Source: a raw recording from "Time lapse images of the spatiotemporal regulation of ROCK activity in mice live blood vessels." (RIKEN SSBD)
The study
Subcutaneous arterioles of living mice were imaged by two-photon microscopy before and after focal laser ablation, using FRET biosensors for ROCK, ERK or PKA or a calcium sensor. Some mice received fasudil, hexamethonium, atropine or PBS.

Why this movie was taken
It is one of several ROCK-sensor recordings under atropine, a muscarinic receptor blocker (dose unknown, presumably given beforehand); PBS is the vehicle control. Top: total sensor fluorescence (structure, not activity). Bottom: FRET/CFP ratio relative to baseline, blue 0.8 through green 1.05 to red 1.3, higher meaning more ROCK activity; dim where signal is weak, grey where a detector saturated. Channel identities are inferred. One optical plane, 145 x 36 µm, 37 frames, 5.01 s apart, 0-179 s. Frames 1-10 are baseline; 11-12 are black, with ablation inferred in this pause; imaging resumes at frame 13 (59 s). The saved target, presumably the ablation site, is 47% across and 12% down the field. The sensor is not specific to smooth muscle. Ratios are uncalibrated, unreliable in burned tissue and flowing blood, and sensitive to focus changes; motion is uncorrected.

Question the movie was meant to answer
With muscarinic receptors blocked, do vessel shape and ROCK activity change after focal laser injury, and if so where and when?

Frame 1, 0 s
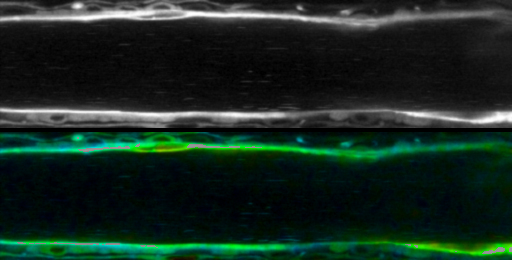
This is a living arteriole cut lengthwise by the optical plane: two walls enclose a lumen about 26 µm wide. Sensor-bearing wall cells form a thin, bright line next to the blood, probably endothelium with adjacent muscle. Behind it lie oval profiles, some with dark centres that are probably nuclei excluding the sensor. Several fit smooth muscle cells, which wrap around the vessel and are therefore cut across, but shape alone cannot identify them.

In arterioles generally, calcium activates myosin light-chain kinase, while ROCK restrains myosin phosphatase, so the muscle holds tension and sets the diameter. Acetylcholine can relax vessels through endothelial muscarinic receptors and nitric oxide, or contract muscle directly. Atropine blocks both routes, so the coming injury at mid-length on one wall asks whether constriction and ROCK signalling need muscarinic input.

For now the arteriole is open and uninjured. Its walls run nearly parallel, with a shallow inward bend beyond the target, and short streaks in the lumen suggest moving blood cells. ROCK ratios lie mostly near or somewhat below baseline, with higher patches in both walls; saturated stretches of the lining give no reading. This single frame cannot separate that patchiness from ordinary fluctuation or slight focus shifts.

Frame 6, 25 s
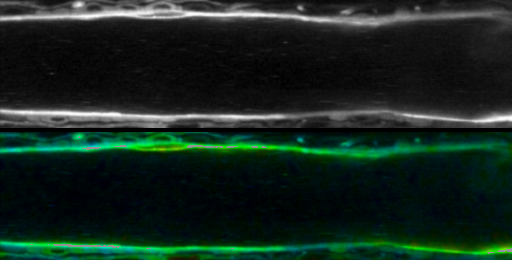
The arteriole is holding steady tone: over 25 s both walls keep their positions and the lumen keeps its width, with no progressive constriction or dilation. Smooth muscle tension and blood pressure are therefore probably in balance, and spontaneous vasomotion, which in many arterioles cycles over seconds to tens of seconds, is not evident. New short streaks in the lumen in every frame fit continuing blood flow.

ROCK ratios show no sustained rise or fall. The higher patches, in a lens-shaped profile in the target-side wall and along the far stretch of the opposite wall, keep recurring in the same places. This weakens random fluctuation as their explanation, but they could be cell-to-cell differences in ROCK activity or optical bias. The opposite wall's cell layer looks thicker, then thinner, then thicker again without narrowing the lumen, which suggests pulse or breathing moving it through focus rather than contraction. Any injury response must exceed this flicker.

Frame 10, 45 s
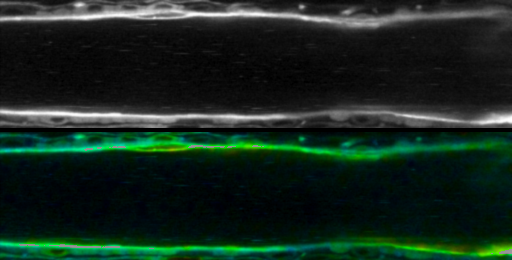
The arteriole reaches the end of its baseline with tone unchanged: both walls stay where they were, the lumen keeps its width, and fresh streaks in each frame fit continuing flow. Contractile force and blood pressure therefore still appear balanced. That constancy does not reveal what atropine does, since resting tone may never have depended on muscarinic input.

ROCK ratios stay flat at the target and along most of the wall, and the lens-shaped profile keeps its higher value. The exception is the far end of the opposite wall, where the ratio reads somewhat higher from about 30 s and remains patchy at 45 s. The lining there also thickens and gains a blurred fringe on its lumen side, so tissue shifting through focus is the likelier cause; a local rise in ROCK activity is possible, but no narrowing accompanies it. Because this drift precedes injury, a later high ratio at that end would be weak evidence of a wound response.

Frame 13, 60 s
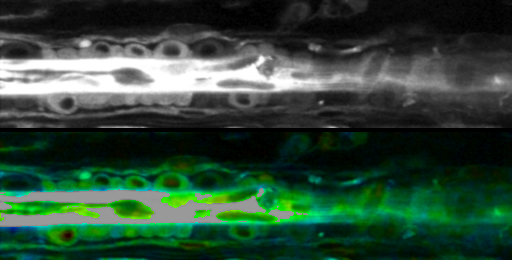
The arteriole has clamped down during the unseen gap around ablation. The open lumen is gone: both walls have moved inward, leaving a bright core about 9 µm across where there had been 26 µm of blood, and flow streaks are no longer visible. Round, plump profiles with dark nuclei now line both sides, as expected of circular muscle cells shortening and thickening, probably driven by fast calcium-dependent contraction. Ragged material near the target, now well inward, is probably the wound carried in by its wall. Beyond it, transverse bands suggest the plane grazes muscle, so a depth shift may exaggerate the narrowing.

The core is probably endothelium crowded together or cut face-on, its dark spindles being nuclei or residual lumen; the earlier bright lining was therefore mainly endothelium, not muscle. Saturation hides its ROCK reading. Muscle cytoplasm shows moderate, uneven ratios rather than a uniform surge. If atropine was effective, this constriction did not require muscarinic receptors.

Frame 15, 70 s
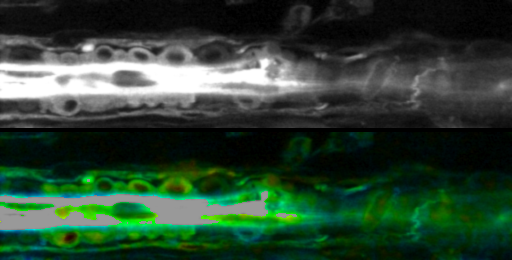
The arteriole holds its constriction rather than recoiling: the endothelial core stays about 9 µm across and the round muscle profiles keep their plump shape on both sides. No open lumen reappears. The fastest shortening therefore finished before imaging resumed, and the muscle is now sustaining force. The dark spindle beside the wound fades, while the larger one farther back persists; the endothelium may be packing tighter, or the plane may be slipping slightly.

ROCK ratios edge up in several muscle profiles behind the wound on the target side, and in a small cluster opposite. In smooth muscle generally, ROCK restrains myosin phosphatase and so maintains force after the calcium trigger, which would fit a modest rise following constriction. The increase is still small, and a profile opposite the wound reads lower as it blurs.

Past the wound, a zigzag strand, possibly a cell border or nerve fibre, comes into view across the vessel, strengthening the case that the plane grazes its surface there.

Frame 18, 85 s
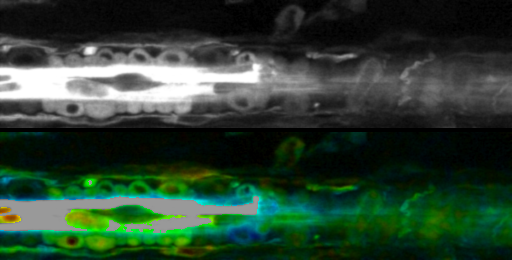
The arteriole sustains its constriction: the endothelial core is still 9-10 µm across and no open lumen returns. Muscle shortening therefore appears near completion. On the far side the profiles round into a scalloped row, which could be slight extra shortening or sharper focus.

ROCK ratios in muscle behind the wound rise modestly during this hold, with different timing in the two walls. Target-side cells peak near 75 s, about 7-9% above the pre-injury wall, then ease by 85 s but stay raised; opposite-wall cells climb more slowly, to about 5-7% above. This fits ROCK helping to sustain force after the trigger. However, dim cells outside the vessel rise too, so the change is not specific to muscle, and altered focus may contribute. Muscle flanking the wound instead falls gradually on both sides, by about 10% opposite it. A decline over some 20 s fits spreading cell injury better than instant bleaching by the shot, though true ROCK loss is possible.

Inside the core, a large oval with a raised ratio emerges beside the dark spindle, which becomes more tapered. The oval is probably an endothelial cell body or a trapped blood cell, and the spindle could be residual lumen; its high ratio is not evidence about muscle.

The wound edge and zigzag strand shift 2-3 µm toward the muscle behind the wound, whose profiles barely move, suggesting local tissue pull or changing depth.

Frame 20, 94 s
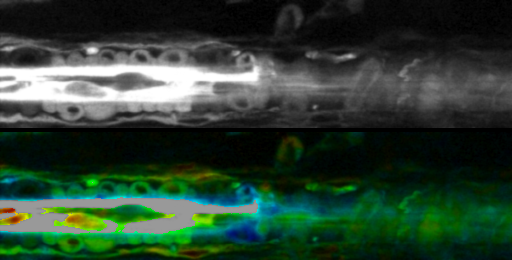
The arteriole stays fully constricted: the endothelial core remains about 10 µm across, and the muscle profiles bordering it hold their positions. Inside the core, the dark spindle's tapered tail lengthens away from the wound, nearly reaching the slits farther back. This continuity favours a compressed residual lumen over a nucleus. The seam lengthens without the core widening, so endothelial folds may be resettling, or the plane may be slipping; one opposite-wall muscle nucleus flattening from round to oval supports the latter. Reopening is not evident.

ROCK ratios in muscle behind the wound now fall while the cells are still shortened: target-side cells come back to within 1-3% of the pre-injury wall, and opposite-wall cells lose roughly half of their rise. If this reflects ROCK activity, the sustaining signal is fading before any visible relaxation, which could leave the muscle less able to resist pressure; a focus change remains possible. Cells flanking the wound read progressively lower, especially opposite it, which could be sensor damage or dying cells rather than true ROCK inactivation.

The elongated oval in the core, about 12 µm long, is probably an endothelial nucleus; its rising ratio is unreliable beside saturated cytoplasm.

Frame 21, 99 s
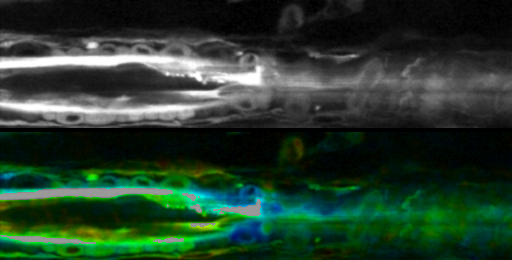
Behind the wound the arteriole suddenly reopens. Within 5 s the endothelial linings part, the tube they form widens from about 10 to about 16 µm, and a dark lumen returns. Both walls move outward and their muscle profiles flatten, which fits real distension better than a focus slip. Blood pressure is probably forcing the collapsed lumen open as muscle yields or relaxes; such speed suggests a mechanical pop. The lumen tapers shut at the wound, and the vessel beyond it barely changes, so constriction now persists mainly there. Beaded material at the taper could be torn endothelium or adherent blood material.

Muscle ROCK ratios barely change across the pop itself; their decline had already begun by 94 s, while the muscle was still shortened. Reopening therefore follows a falling ratio, which fits weakening muscle but does not prove it caused the opening. Cells flanking the wound remain low.

The dark spindle merges with the new lumen, leaving only a shallow recess in the target-side lining with no sensor-bearing layer closing it off from the blood. This supports its reading as residual lumen that pressure has now opened. The former oval probably became the pale bulge on the opposite lining.

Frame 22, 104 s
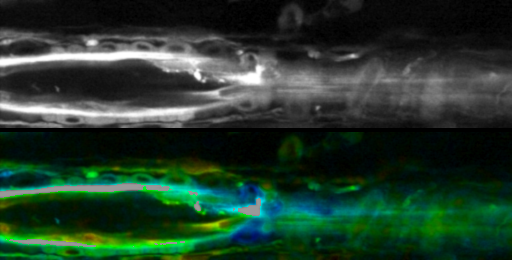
Behind the wound the arteriole keeps distending, but more slowly. After gaining about 6 µm in the previous interval, the endothelial tube adds roughly 2 µm, with both walls moving outward. On the opposite side the muscle layer thins and its dark nucleus flattens, while both endothelial linings narrow and the pale folds on the lumen side partly smooth out. Together these changes support pressure stretching the wall as muscle yields or relaxes, and fit a rapid opening followed by slower distension.

Small bright specks now appear in the lumen, probably blood cells or debris. They suggest blood has entered, but do not prove through-flow, because the lumen still tapers shut at the wound, where beaded material persists. Beyond it the vessel shows no reopening; shifting surface detail probably reflects depth.

Muscle ROCK ratios behind the wound remain near their previous values, close to baseline on the target side and a few percent above it opposite, so this step of widening brings no further clear decline. The low readings flanking the wound persist and remain suspect as signs of damage.

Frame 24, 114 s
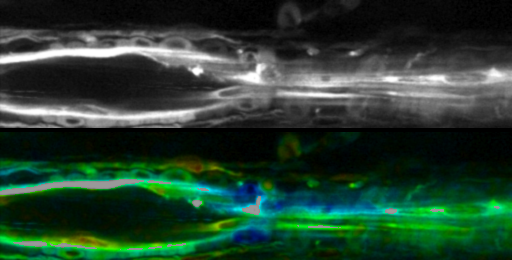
Behind the wound the arteriole is still distending slowly: the linings move another 2 µm or so apart, both walls yielding, and the pale folds on the opposite lining smooth out further. Long streaks along the lumen at 109 s, fewer by 114 s, fit moving blood cells, so blood probably reaches this pocket. It still tapers shut at the wound, where beaded material persists, so passage through is unproven.

Beyond the wound, the muscle bands fade and lengthwise endothelial strands emerge, abruptly by 109 s and sharper at 114 s. The plane now cuts deeper into the vessel there, either because tissue shifted or because filling pushed the wall up through it. With strands only about 5 µm apart and no dark lumen between them, the endothelium is probably still folded tight under constricted muscle.

The near-baseline ROCK ratios there belong to newly exposed endothelium and are not a rise. Behind the wound, opposite-wall muscle loses the last few percent of its earlier rise and is back near its pre-injury ratio by 114 s, as target-side muscle nearly was before. The muscle therefore lengthens as its ratio settles, consistent with relaxation, although thinning cells are also harder to read. Cells flanking the wound stay very low.

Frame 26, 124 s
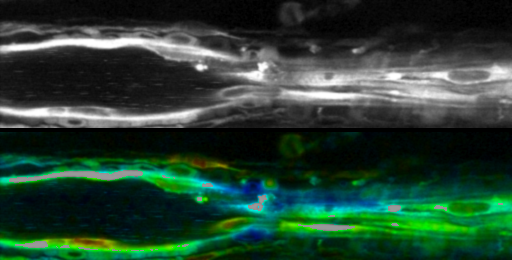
Blood flow behind the wound appears to stall or slow, then resume as the arteriole widens further. At 119 s the lumen holds rounded, resolvable bodies, as expected of blood cells barely moving while scanned. By 124 s many short streaks fill the lumen, fitting fast cells. Over that second step the endothelial tube gains about 3 µm, more than in the step before, mostly by outward movement of the target-side wall, whose muscle profiles flatten. Returning flow and pressure probably stretch yielding or relaxing muscle, though the inner width remains short of its original 26 µm.

Such flow needs an outlet: a narrow passage past the wound, an unseen branch or leakage. Beyond the wound, endothelial strands spread and dark slits and an oval nucleus sharpen, suggesting early unfolding or a deeper plane; no streaks show passage there.

Muscle ROCK ratios barely change. The persistently high patch on the opposite lining lies over an endothelial bulge, so it is not evidence of muscle activation. Wound-flanking cells stay low.

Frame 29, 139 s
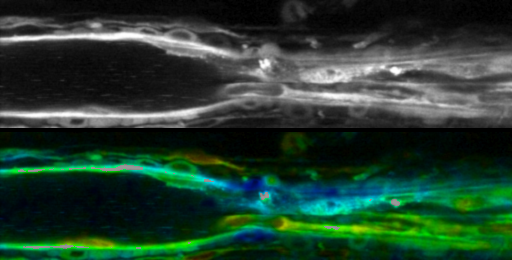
The arteriole is beginning to reopen past the wound. A dark cleft separates the two endothelial layers near the neck by 134 s, and by 139 s it runs on toward the far end, a few µm across at most. Pressure is probably peeling apart folded endothelium as the muscle around it yields, which supports the early unfolding suspected at 124 s. The fading far nucleus shows that depth is also changing. The cleft appears to meet the open lumen through a thin slit, but no streaks show flow through it. The bright body at the taper comes away from the lining, moves about 7 µm toward the wound by 134 s while shrinking, and is gone at 139 s. It was probably loosened and carried by blood pressing toward the narrow passage; the beaded material persists.

Behind the wound, the lumen gains about 2 µm, mostly on the target side, and its lining thins; streaks continue.

Muscle ROCK ratios there stay similar. Beyond the wound, target-side endothelium reads low and looks granular, probably laser-injured, while the opposing layer reads modestly high; neither reports muscle. The opposite-lining patch fades as its bulge flattens, reinforcing its endothelial origin.

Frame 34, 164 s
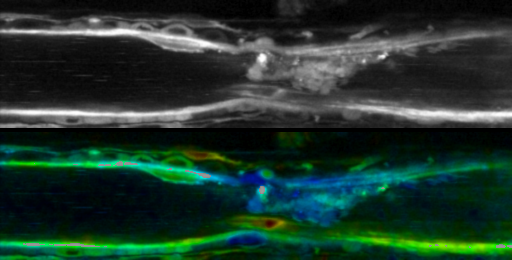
The arteriole beyond the wound now opens fully, leaving the constriction as a short waist at the injury. The cleft broadens by 144-149 s and folded endothelial strands flatten onto the opposite wall; by 164 s the far lumen is over 20 µm wide, roughly matching the near side. Muscle there has probably yielded or relaxed under pressure, as it did earlier behind the wound. Streaks on the far side from 154 s fit moving blood. A narrow dark gap along the opposite wall makes passage through the waist likely, though filling from the far end remains possible.

On the target side, the granular endothelium loses its nuclear outline and becomes a lobed mass bulging into the lumen, with a smaller lobe at the taper. Dying endothelium may be swelling or detaching, or sensor-bearing platelets may be gathering; nothing here identifies them.

Muscle ROCK ratios behind the wound stay at their pre-injury level during this reopening. The endothelial bulge opposite the wound reads higher, possibly local ROCK activation or an artefact as it fades. The mass reads low, which does not settle its identity: injured cells flanking the wound read low, but so did the rounded bodies that hung in the lumen at 119 s.

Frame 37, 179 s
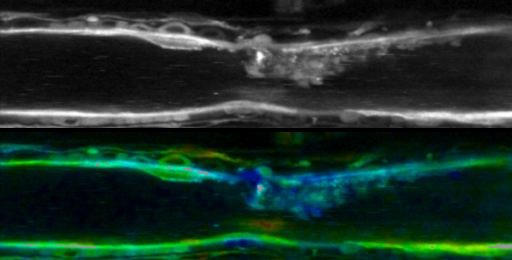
Blood is probably now passing through the waist. The lumen between the wound-side mass and the opposite wall widens from about 3-4 to 7 µm as the mass loses bulk and the hazy endothelial fold opposite fades, either flattening or leaving focus. Streaks run on both sides and into this gap.

The mass keeps changing outline and loses about a quarter of its area in the plane. It breaks into lobes and small rounded units, its far edge frays lengthwise, and a continuous wall line persists behind it. This shifts my 164 s reading toward sensor-bearing platelets or other adherent blood cells, remodelled or shed by flow, rather than one swelling endothelial cell, though neither is identified.

Muscle ROCK ratios away from the wound remain at their pre-injury level, and the high patch opposite dims with its fold, weakening the case for local activation. Constriction has largely reversed, to about 22 µm behind the wound versus 26 µm before. The muscle therefore ends near its starting ratio after a modest rise during constriction that faded around reopening. If atropine worked, neither constriction nor reopening needed muscarinic input, though atropine could still have altered their strength or timing.

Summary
An arteriole's diameter reflects a balance between circular muscle pulling inward and blood pressure pushing outward; ROCK can sustain muscle force by restraining myosin phosphatase. From 0 to 45 s this balance was steady, with a lumen about 26 µm wide. When imaging resumed after ablation (59-60 s), the muscle had clamped the vessel down: its cells looked round and plump, and the endothelium was crowded into a core 9-10 µm across without an open lumen. Constriction held until 94 s. Meanwhile muscle ROCK ratios behind the wound rose modestly, peaking near 75 s on the target side and 80-85 s opposite, and were already falling by 94 s. By 99 s the endothelial layers behind the wound had parted abruptly, probably because pressure overcame yielding or relaxing muscle, and this segment then widened more slowly; muscle ratios were back near baseline by 114 s. A cleft opened beyond the wound at 134-139 s, and that side exceeded 20 µm by 164 s. A lobed mass, perhaps adherent platelets or injured endothelium, remained on the wounded wall, but the waist widened to about 7 µm by 179 s and blood probably passed.

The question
Partly answered. Vessel shape clearly changed: compare the open vessel at 0-45 s with constriction at 60-94 s, reopening behind the wound from 99 s, and reopening beyond it from 134 s. Depth shifts may exaggerate the narrowing, especially beyond the wound, and its onset fell in the unseen gap. ROCK activity is less certain. Muscle behind the wound showed a brief rise of about 5-9% in both walls during constriction, which faded before and during reopening; cells outside the vessel also rose, and focus can shift ratios by several percent. Wound-flanking cells fell gradually from about 65 s, probably from damage. Saturation hid much of the endothelium. If atropine worked, constriction and recovery did not require muscarinic receptors. Two PBS recordings of the same study also show arterioles closing and reopening, while another atropine arteriole stayed narrow until about 175 s, so timing varies and these few movies cannot show whether atropine changed it.

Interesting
1. The muscle ratio began falling while the vessel was still clamped, then the two sides reopened separately: abruptly behind the wound by 99 s, but beyond it from about 134 s. Fading ROCK support may let pressure peel apart folded endothelium that holds the lumen shut. The sequence is fairly certain, the mechanism a guess. Faster volume imaging with labelled plasma, controlled pressure and a ROCK inhibitor could test it.

2. The wound-side mass bulged into the lumen by 164 s, then broke into small units and lost bulk while a wall line persisted behind it. Its low ratio matched rounded bodies in the lumen at 119 s, and clots after laser injury elsewhere deform and fragment in flow (PMC10771506). I lean moderately toward adherent blood cells over detaching endothelium; labelled platelets and an endothelial marker, with and without platelet inhibition, would separate them.

3. Low ratios developed gradually in cells on both sides of the wound, including the opposite wall, and persisted there at 179 s; a PBS arteriole shows similar low cells, so atropine is not needed for them. Injury may have spread across the vessel, or ROCK may truly have fallen; damage seems likelier. A phosphorylation-dead control sensor, a cell-death dye and myosin phosphatase phosphorylation staining would test this.

